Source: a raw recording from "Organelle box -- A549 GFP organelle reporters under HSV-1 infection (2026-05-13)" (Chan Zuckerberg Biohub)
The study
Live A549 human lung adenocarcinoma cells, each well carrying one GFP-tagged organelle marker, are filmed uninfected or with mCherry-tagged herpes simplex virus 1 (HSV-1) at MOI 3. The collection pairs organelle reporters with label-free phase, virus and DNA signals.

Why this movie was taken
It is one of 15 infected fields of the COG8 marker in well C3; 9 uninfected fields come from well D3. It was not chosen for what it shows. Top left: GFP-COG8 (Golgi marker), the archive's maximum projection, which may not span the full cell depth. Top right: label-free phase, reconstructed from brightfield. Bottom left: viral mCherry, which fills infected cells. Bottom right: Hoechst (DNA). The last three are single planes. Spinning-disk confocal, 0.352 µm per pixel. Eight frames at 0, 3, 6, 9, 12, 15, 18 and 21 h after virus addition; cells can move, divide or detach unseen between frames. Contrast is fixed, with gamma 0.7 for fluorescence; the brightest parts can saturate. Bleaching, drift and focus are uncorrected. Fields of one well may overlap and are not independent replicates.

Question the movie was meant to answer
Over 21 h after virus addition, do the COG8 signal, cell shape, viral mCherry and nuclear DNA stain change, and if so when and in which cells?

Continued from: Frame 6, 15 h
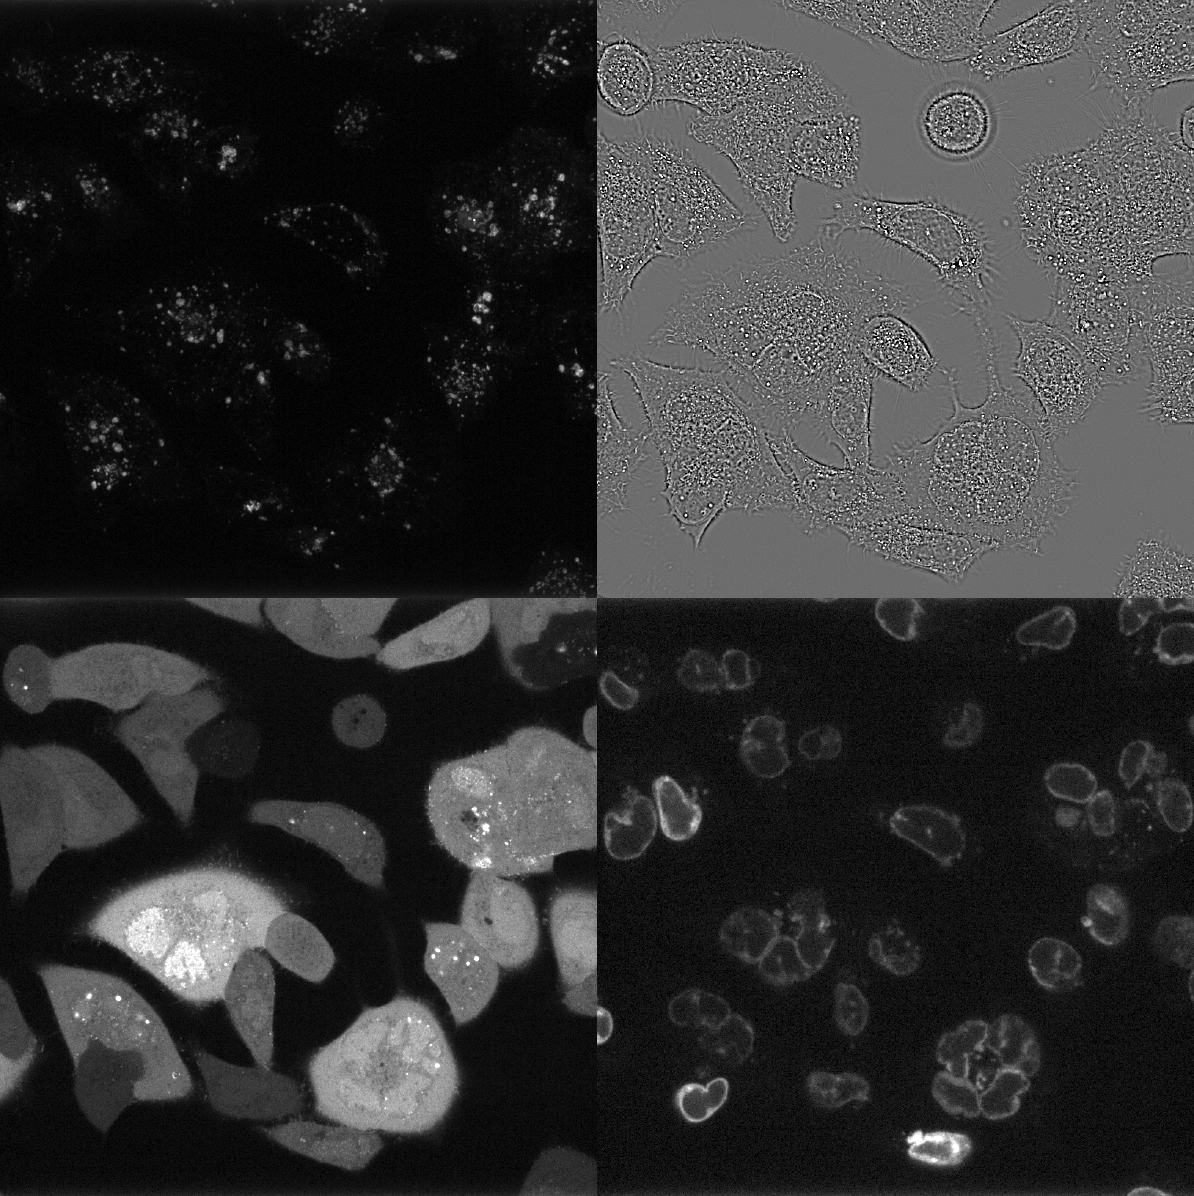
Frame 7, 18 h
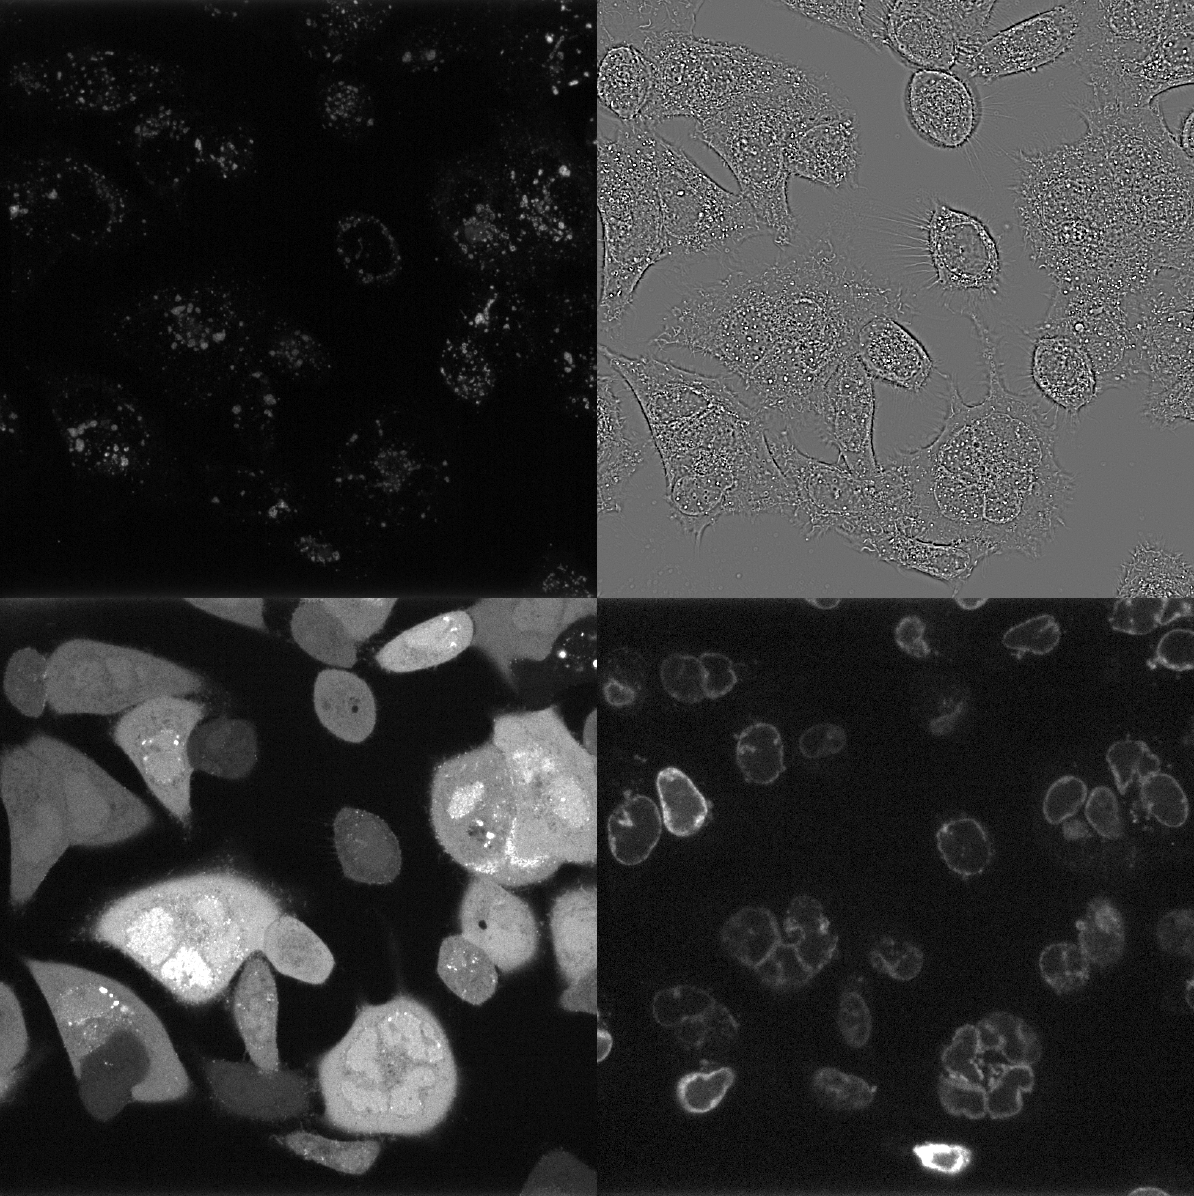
Late infection is rounding a few cells and bringing the slower cells forward. The elongated cell at mid-field has pulled in its long ends, leaving retraction fibres, and the puncta-rich cell above the lower syncytium has rounded; both hold COG8 as scattered puncta. Infected cells commonly round as their cytoskeleton and adhesions are dismantled, though ordinary motility could contribute. Adhesion is not failing generally: most other cells stay spread and the cell-free area does not grow (about 25% at 15 h, 24% now).

The tapered cell near the top has brightened sharply, with mCherry in its nucleus and puncta around it. Its neighbour, brighter than at 15 h but still only about a quarter as bright as the tapered cell, has lost its compact COG8 cluster, so Golgi breakup can precede strong mCherry.

The binucleate cell and its neighbour are probably not fused: a straight mCherry step separates them, although phase shows no clear border. The neighbour is now the brighter, and its nuclei carry bright patches, suggesting its own viral expression. Granules line the border, possibly virus sorted to the junction.

The nucleus beneath the lower syncytium, among the brightest in Hoechst since the start, has brightened further as its cell narrows. Its area has fallen by only about a tenth, so this is weak evidence of death. The two large syncytia change little.

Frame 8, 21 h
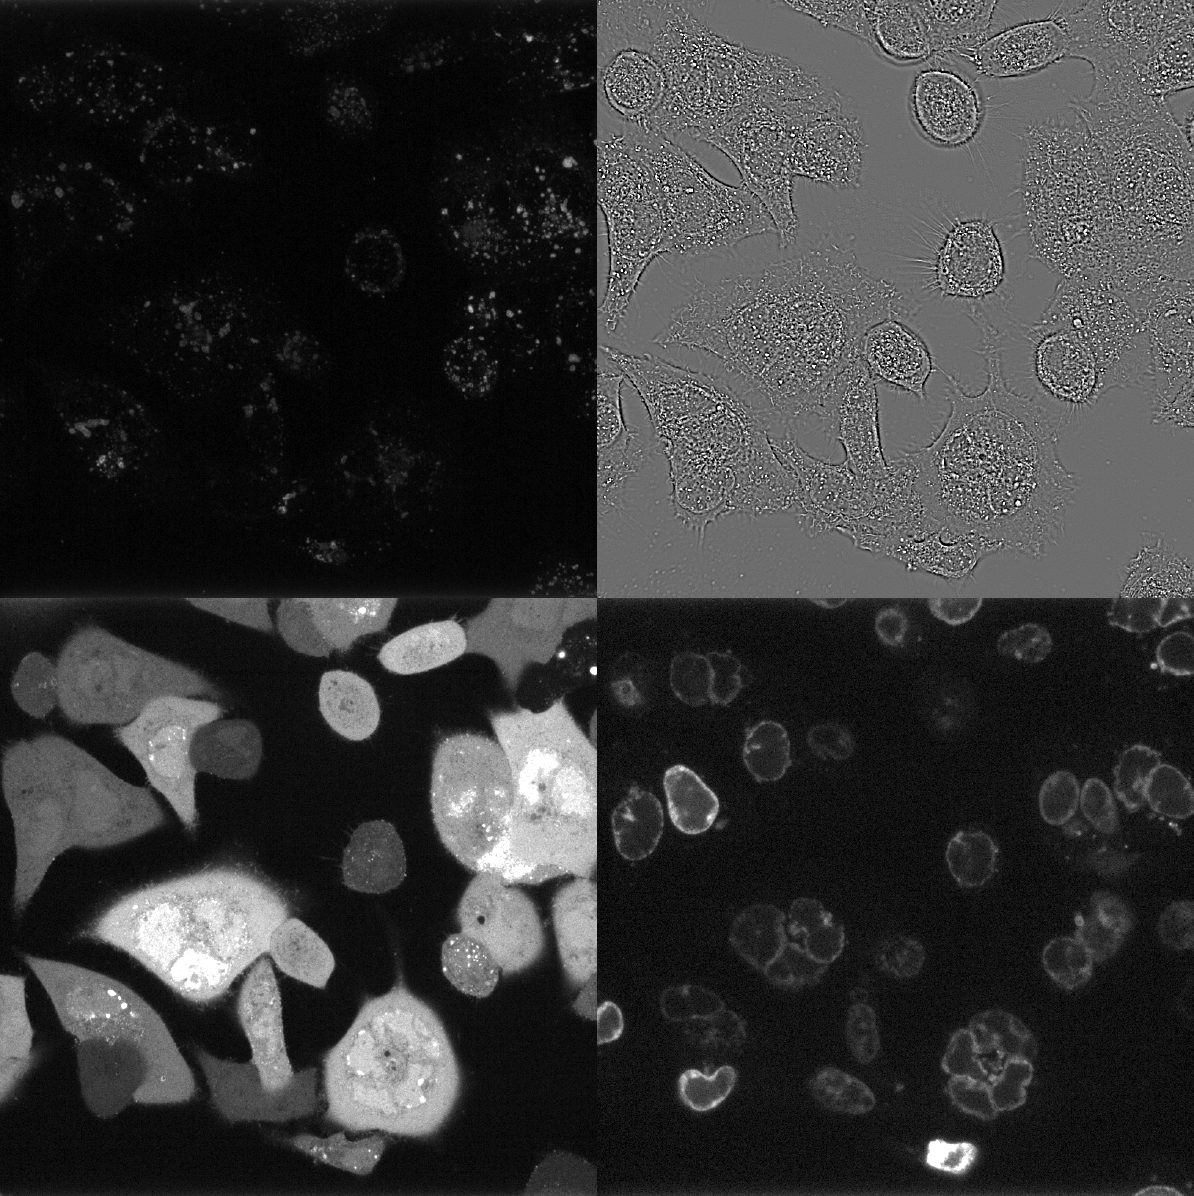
Late infection is still adding viral protein to cells already expressing it, and redistributing it, rather than starting in new cells. At the border of the binucleate cell, the granules have built into a dense mCherry mass. The neighbour has brightened further and its nuclear patches are now near saturation, so the step persists and these cells still look unfused. HSV-1 is known to deliver particles to cell contacts, helped by its glycoproteins gE and gI [PMC8704881], and this may be such a site, but trapped protein could look similar.

The binucleate cell's large nuclear patch has broken into smaller ones and the lower syncytium has gained bright nuclear granules. Viral protein may be reorganising within nuclei, though these are single planes.

COG8 is dimmer and finer in many cells, with no ribbon rebuilt, so Golgi dispersal persists, unlike after mitosis. The field's COG8 signal is now about 64% below its 0 h level, whereas two uninfected fields hold theirs while their cells multiply. Bleaching alone is therefore an unlikely cause; shutoff of host protein synthesis, leaving turnover and bleaching unreplaced, is a plausible one.

The rounded cell near the top gains mCherry, and the one above the lower syncytium gains puncta, but the mid-field cell does not brighten. The intense Hoechst nucleus stays bright and its cell remains attached, so death is unproven. Weakly mCherry cells persist beside bright ones, so infection remains asynchronous.

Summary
Before viral expression, A549 cells kept COG8 in compact ribbons beside smooth nuclei. Mitosis scattered it, but daughters rebuilt clusters by 3 h. HSV-1 is known to replicate DNA in nuclei, push host chromatin to their edge [PMC6832731], and fragment the Golgi [PMC5572415], so both compartments were expected to change.

mCherry appeared by 6 h in two groups of crowded, probably fused cells, while several cells showed COG8 tubules and others contracted. By 9 h mCherry was detectable in most cells, Hoechst had moved into nuclear rims and strands, and many Golgi had become puncta and small rings. Nearly every cell was mCherry-positive by 12 h, but onset was staggered, with slower cells brightening through 15–21 h as their COG8 dispersed. Bright nuclear patches probably mark replication compartments. Some contracted cells flattened again from 12 h, a few rounded late, and most stayed attached, so extensive lysis was not seen. COG8 ended finer and dimmer, with no ribbon rebuilt, and no dividing cell was seen after 0 h.

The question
Yes, all four readouts change. mCherry appears first at 6 h and widely by 9–12 h. Hoechst forms rims in at least two nuclei at 6 h, one crowded and one not, and in many by 9 h. COG8 goes from ribbons (0 h) to tubules in some cells (6 h) to puncta in many (9–12 h). Cell-free area grows from about 16% (0–3 h) to 20% (6 h) and 28% (9 h), then eases to about 24% by 18 h. Timing differs between cells; those with late mCherry generally kept compact COG8 longer, with exceptions.

In two uninfected fields (another well), COG8 stayed in ribbons, no Hoechst rims were seen, gaps closed by 12 h and nuclei rose from about 30 to 50 or more, while this field stayed near 30. Contraction is therefore an early, infection-associated change, although it begins before mCherry is visible. COG8 signal fell about 64% by 21 h here and 55–62% in two other infected fields, but held steady in the uninfected ones; the fall had begun by 3 h. Bleaching alone is an unlikely cause. Overall Hoechst dimming occurred in uninfected cells too, so only its redistribution is informative. The wells are single and fields are not independent, and three-hour sampling hides the order within cells.

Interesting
Nuclei formed a rosette around one COG8 mass in the lower multinucleate body (9–21 h), and at 12 h nuclei within the middle one differed in mCherry. Fusion may gather nuclei around pooled centrosomes while each nucleus replicates virus on its own schedule. Confidence is moderate. Mixing differently labelled cells, blocking glycoprotein B and labelling centrosomes would test this.

At 9 h a contracted cell near the top had scattered COG8 with mCherry no higher than background, and field COG8 signal was already falling at 3 h. Golgi change may need little late viral protein; host shutoff, which begins with the incoming vhs protein [PMC7925104], could lower the reporter early. Confidence is low to moderate. A second Golgi marker, faster imaging, a vhs-deficient virus and a viral DNA polymerase inhibitor could separate these.

mCherry granules built into a mass at the binucleate cell's border (18–21 h). The neighbour, dimmer at 12 h and matched at 15 h, ended brighter, favouring its own expression over fusion. The mass may be virus sorted to the contact; confidence is low. Capsid labelling, electron microscopy and a gE-deleted virus would test this.

